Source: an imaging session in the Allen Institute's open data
# Spot cells and gap cells: deep visual cortex responds strongly to a nearly empty screen

A drifting grating that fills the screen is the standard way to excite visual cortex. In this patch of deep cortex, in a mouse that ran for half the session, two groups of cells fired hardest when there was very little to see. One group kept firing while a few small spots flickered on a grey background. The other fired when a grating vanished. Each held about one cell in eleven or twelve, and under its own conditions, with the mouse running, each supplied roughly half of all the activity recorded.

The mouse added a surprise of its own. Without any task or reward, it tended to stop and run at the same moments of a film, showing after showing.

## The circuit and the experiment

The cells are excitatory neurons in the primary visual cortex (V1) of a four-month-old male mouse. They lie 434 to 514 µm below the surface, a depth that should correspond mainly to layer 5. That layer combines input from the thalamus and the layers above, and sends results to other cortical areas, the striatum and the midbrain. The recording does not tell which cell projects where.

The neurons made the calcium indicator GCaMP6s and were imaged in six planes, six times a second, for an hour. Many appeared in more than one plane, so the 1,108 outlined profiles amount to about 647 cells. Below, "activity" and "firing" mean the rises in calcium that accompany spikes, not counted spikes.

The head-fixed mouse was free to run. It saw full-screen gratings and gratings in a 30° window, each lasting two seconds and followed by one second of grey. It also saw scattered black and white spots, photographs, five minutes of plain grey, and a 30-second film shown 30 times. Most stimuli came in an early and a late block, so a cell picked out in one could be tested in the other.

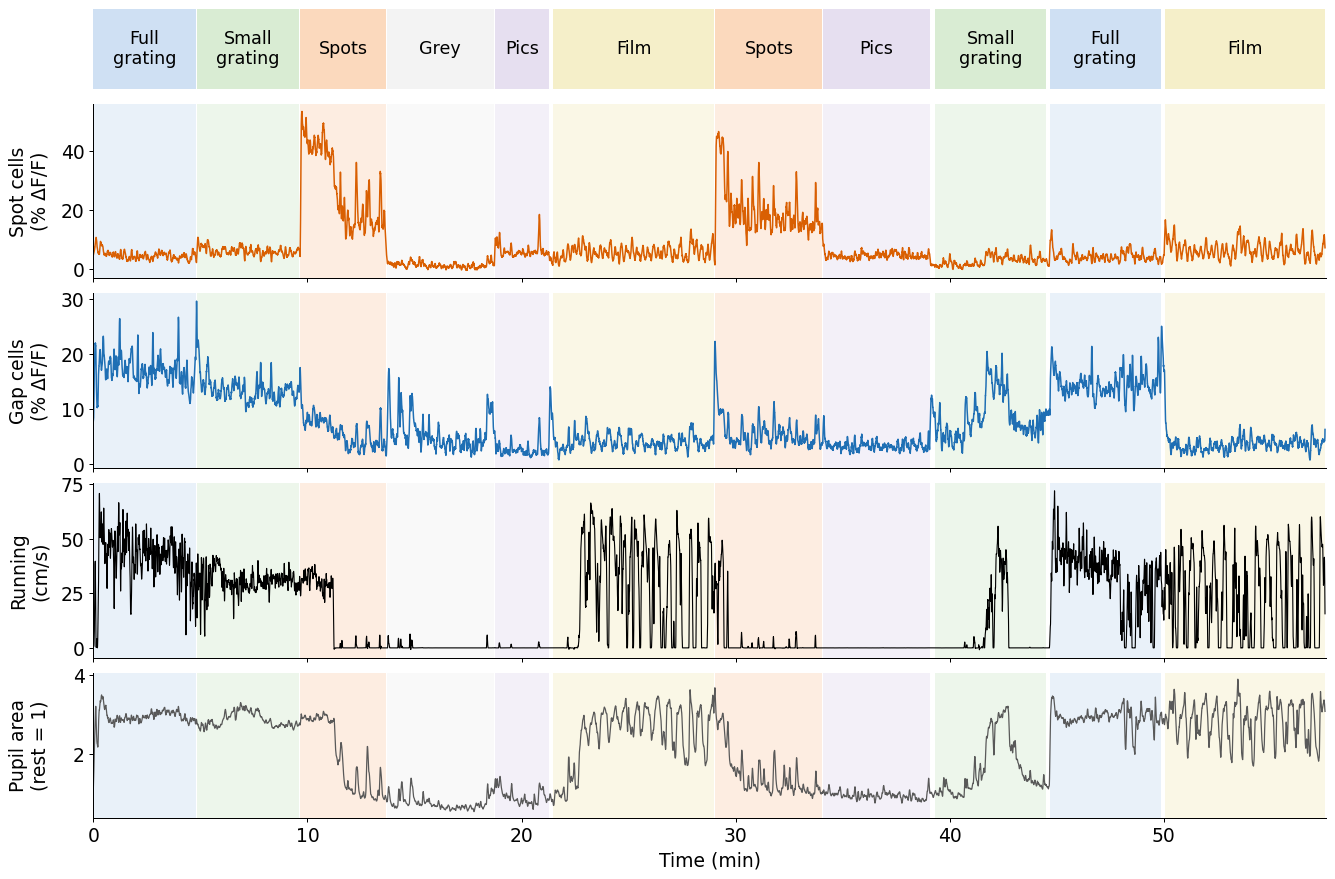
The mouse ran 47% of the time, averaging 36 cm/s, with a pupil 2.6 times its resting area. The upper traces show the fluorescence of the two groups, each rising in its own blocks. Vision reached most cells: 64% followed the film reliably, 37% were tuned to full gratings and 17% had a receptive field that the spots could map, against 1% expected by chance. The photographs were seen almost entirely at rest, so they are left out of the comparisons made during running.

## 1. A few flickering spots keep one group firing

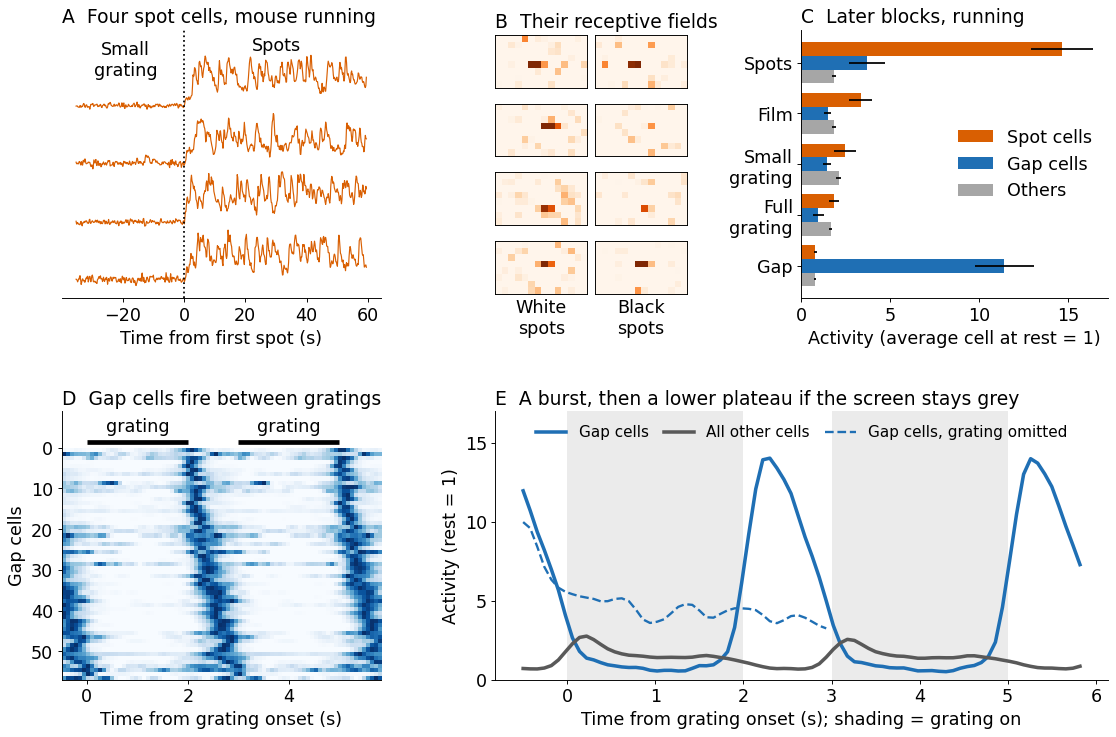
The spot display held about six squares at a time, each roughly 9° wide, replaced three times a second. They covered 5% of the display. Yet 55 cells (8.5%) were more than three times as active under these spots as under the other stimuli, with the mouse running throughout. I call them spot cells. Panel A shows four striking ones.

The preference lasted. In the second spot block, 19 minutes later, the mouse ran for only half a minute, but in that time 47 of the 55 met the same standard, with a median ratio of six. The group was then eight times as active as under full gratings and four times as active as under the film (panel C). It supplied 41% of all activity under spots (22% at rest) and 10% under full gratings. It also tired little: after more than a minute of spots it kept about 70% of its opening activity.

These cells were responding to particular places. Forty-one had a mappable receptive field, compared with 12% of other cells, and a typical field covered just two squares (panel B). Seventeen of the 41 answered both white and black at the same location. Even the 30° grating was a poor stimulus. The 23 spot cells whose fields lay inside its window were six times as active under spots as under that grating, averaged over its directions.

The group has no sharp border. Thirty further cells met the standard in the second block, 20 spot cells were tuned to full gratings, and 38 responded at some reliable moment of the film. They are best seen as the far end of a range of preferences.

The likely mechanism is a small excitatory centre with strong suppression around it, so that an isolated spot works and an extended pattern cancels itself. A preference for abrupt change could contribute, because the spots flashed while the gratings drifted slowly. That these cells serve to detect small objects is a guess.

## 2. Another group fires when the grating disappears

Fifty-seven cells (8.8%) were clearly more active in the grey second after a full grating than during it. Two were also spot cells, where chance would give about five. In the late block, three-quarters of an hour on, 50 of these gap cells showed the effect again. As a group they were 12 times as active in the gap as during the grating (seven times by a more conservative estimate), and they supplied 59% of all activity in the gap. Because of them, the population as a whole was as active between full gratings as during them. They also fired after small gratings, about half as strongly.

Gap cells did not all fire at once (panel D). Most peaked between 0.1 and 0.8 seconds after the grating ended, and each kept its place in that order from one block to the next (correlation 0.74). Which grating had just ended mattered little: the typical gap cell fired more after than during all 24 kinds. A faint trace remained, since the group identified the vanished direction on 20% of trials, where chance is 8%.

On eight trials the grating was omitted. The cells then settled to a plateau about a third as high as their burst, and gave no new burst when the missing grating would have ended (panel E). The burst therefore needs a real stimulus to end; the three-second rhythm alone does not produce it. Its size was unrelated to how fast the mouse was running. All 57 cells still favoured the gap once the glow of surrounding tissue was fully subtracted.

Cells that are suppressed by contrast are well known, and are usually put at 1 to 5% of visual neurons. One survey of mouse V1 found such suppression common in VIP interneurons and rare in excitatory cells, with layer 5 cells almost all preferring high contrast (Millman et al., eLife, 2020). Only about half the gap cells, some 4% of all cells, met the usual test of firing reliably more on blank trials than during gratings. The rest may simply respond to a stimulus ending. The probable cause of the burst is broadly tuned inhibition during the grating, followed by a rebound when it lifts. Input from contrast-suppressed cells in the thalamus would be an alternative.

## 3. On a blank screen, many gap cells follow arousal

During the five minutes of plain grey the mouse fidgeted only a few times, and its pupil widened and narrowed. While it sat still, the summed signal of the gap cells followed the pupil closely, with a correlation of 0.72. Spot cells reached 0.22, as did the other clearly recorded cells. Shifting the gap cells' trace in time gave about 0.3 at most. Taken singly, about a third of gap cells followed the pupil reliably, against 7% of other cells.

Gap cells also fluctuated together. With the surrounding glow removed, pairs of them correlated at 0.034, against 0.002 for random pairs. About half of this coupling remained after allowing for pupil size and eye position. So cells picked out only by their response to a vanishing grating behaved as a loose team when no grating was present.

A simple reading is that these cells receive a steady drive that grows with arousal, and that visual pattern holds this drive in check. They would then signal something like "alert, and nothing is there". Acetylcholine or noradrenaline could supply the drive, but neither was measured. Small body movements that accompany pupil dilation could also be the source.

## 4. The film paces the mouse's running

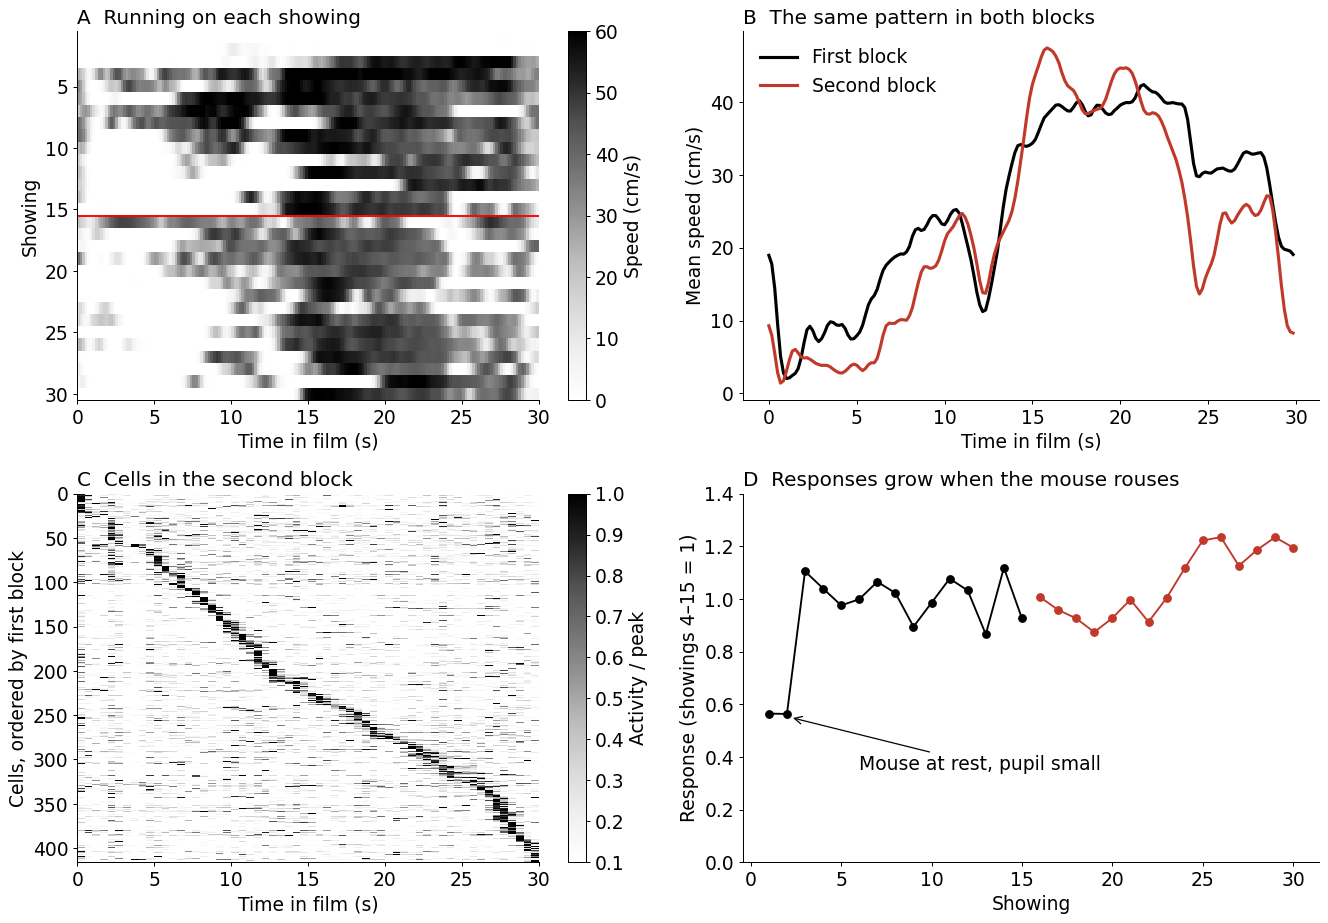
The mouse sat through the first two showings of the film and began to run in the third. From then on it followed a pattern (panels A and B). It averaged 6 cm/s between the first and fifth seconds, hesitated near the twelfth, and averaged 43 cm/s from the fifteenth to the twenty-third. The two blocks, separated by 21 minutes, gave nearly the same speed profile (correlation 0.92). Position in the film predicted 29% of the variance in speed on a held-out showing; randomly shifted showings reached about 6% at most.

The sharpest event was the jump from the film's end back to its start. Average speed had already halved over the last two seconds, but the mouse was still running at 15 of these restarts. In 14 it stopped within 1.2 seconds, typically after 0.56 seconds. At other moments of the film it stopped that quickly only 14% of the time.

The cells marked out the film in fine steps (panel C). Each of the 416 reliable cells tended to fire at one or a few moments, typically staying above half its peak for little more than a second. This sequence was visual and was not produced by the running. Activity patterns from the second block identified the correct second of the film 73% of the time in the first two showings, when the mouse was still.

An abrupt scene change probably triggers a brief reflex arrest, and the earlier slowing could reflect the closing scene or anticipation. Layer 5 projects to midbrain centres that could halt the mouse, but nothing here shows that these cells cause the stops. The film's frames were not available, so the triggering features remain unknown. The practical lesson is firm, however: in this mouse, averaging over repeats of a film does not average away behaviour.

## 5. Running amplifies responses, and a pause removes part of the gain

Responses to spots and small gratings were two to three times larger during running than during prolonged rest. The response to a cell's best spot grew 3.0-fold, the response to a preferred small grating 2.4-fold, and the gap cells' burst after small gratings 2.8-fold. One 35-second run of spots happened to be shown twice, once during running and once mostly at rest. Spot cells were 4.4 times as active on the running pass, and 51 of the 55 changed in that direction. Slow fading of the signal cannot explain this, because their activity returned in full when the mouse ran in the second block.

The film separates two kinds of stillness. In the first two showings, with the mouse at rest and its pupil small, responses at each cell's preferred moments were 56% of their later size, though total activity was only slightly lower. They jumped to full size on the third showing, as the mouse roused (panel D). Later pauses typically lasted four or five seconds and left the pupil at about 80% of its running area. For the same cell at the same moment of the film, running added about 25% over pausing, against about 65% over rest.

A pause therefore removed roughly half the gain, and did so within two seconds. Spot cells were also quick to change. After three stops their activity fell by 38 to 77% within about four seconds, although it held up through one two-second pause.

The gain may have a fast part tied to locomotion and a slow part tied to arousal. That split is tentative, because the pupil lags behind changes of state, the eyes shifted during pauses, and the resting showings came first. Some gain may be inherited from the visual thalamus, where running especially boosts cells with transient responses and sensitivity to fine detail (Aydın et al., Nature Communications, 2018).

## 6. Changing the stimulus changes which cells are active

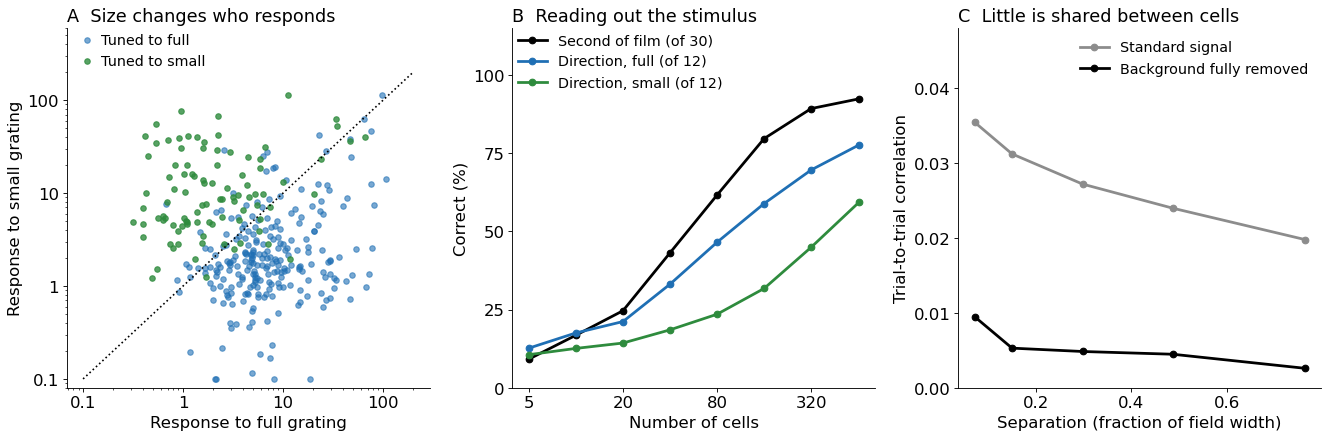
Enlarging a grating did more than turn responses down. It handed the work to other cells (panel A, in multiples of average resting activity). Among 95 cells tuned to the small grating during running, the median cell kept only 22% of its response when the same grating filled the screen. Among 241 cells tuned to the full grating, the median cell kept only 29% when it shrank to the window.

Some of the second group may simply have been looking outside the window, since a third of mapped fields lay beyond it. But of 36 such cells with fields centred inside, 23 still lost more than half their response. The 50 cells tuned at both sizes kept their preferred orientation, to within a median of 13°. Even so, a readout of direction learned from full gratings was right on only 29% of small-grating trials, against 59% for one learned from small gratings.

The same turnover held across spots, small gratings, full gratings, gaps and film. The pattern of which cells were active repeated well between early and late blocks of one condition, with correlations of about 0.7 to 0.9. Between conditions it ranged from −0.05 to 0.35. All these comparisons were made during running, so neither locomotion nor drift accounts for them.

Suppression by the surround is well established in mouse V1, is attributed partly to somatostatin interneurons, and weakens during running (Ayaz et al., Current Biology, 2013). Here it was strong in many cells even at a run. Cells that need the large stimulus probably pool excitation over a wide area, through horizontal or feedback connections. Calcium signals favour bursts, so both contrasts may look sharper than they would in spikes.

## 7. Cells vary almost independently, and a few carry much of the information

Small random samples of cells carried little information (panel B), partly because many cells give only a faint signal at this depth. Twenty random cells identified the second of the film on 25% of trials, 80 cells on 62%, and all 647 on 92%; chance is 3%. Yet the best 20, chosen in one block and tested in the other, reached 74%. The direction of a full grating, one of twelve, was read correctly on 47% of trials from 80 random cells and 78% from all, and the best 80 did about as well as all.

Departures from the mouse's usual speed at each moment of the film were predicted with a correlation of 0.11 from 20 random cells, 0.47 from the best 20 and 0.65 from all. The glow around the cells predicted them equally well, so this signal may partly reflect surrounding fibres or brain movement.

The cells' fluctuations were mostly private. Among the 270 most clearly recorded cells, variations between showings of the film correlated at only 0.024 per pair. The value fell from 0.035 for neighbours to 0.020 across the field of view (panel C), and from 0.027 within a plane to 0.017 across 80 µm of depth. Much of even this was shared with the surrounding tissue: removing that glow entirely left 0.004, which may be an overcorrection.

Similar preferences counted for more than proximity. Pairs that liked the same moments of the film correlated at 0.067, against 0.019 for dissimilar pairs, and the difference survived removal of the glow. Neither spot cells nor gap cells formed clusters. Both were commoner in the upper planes, but not reliably so once the clearer signal there was allowed for. This fits intermingled networks whose members share inputs according to what they respond to, though correlations cannot show the wiring.

## What this session does and does not show

In this one mouse, deep V1 contained intermingled, overlapping sets of cells for isolated spots, small patterns, large patterns and the disappearance of pattern. Each set came back when its stimulus came back, and those that could be compared across states were much weaker at rest. A survey that used only full gratings, scored only the time they were on, and tested a resting animal would probably have classed many of the most active cells here as unresponsive.

Whether spot cells and gap cells are distinct cell types with their own targets is open. Running came in a few long bouts, so comparisons between states rest on few independent episodes. Depth is also uncertain for some cells: 77 appeared in planes 48 µm or more apart, too far for one cell body, which points to an optical ghost image. Each was counted once, but fine claims about sublayers would not be safe.

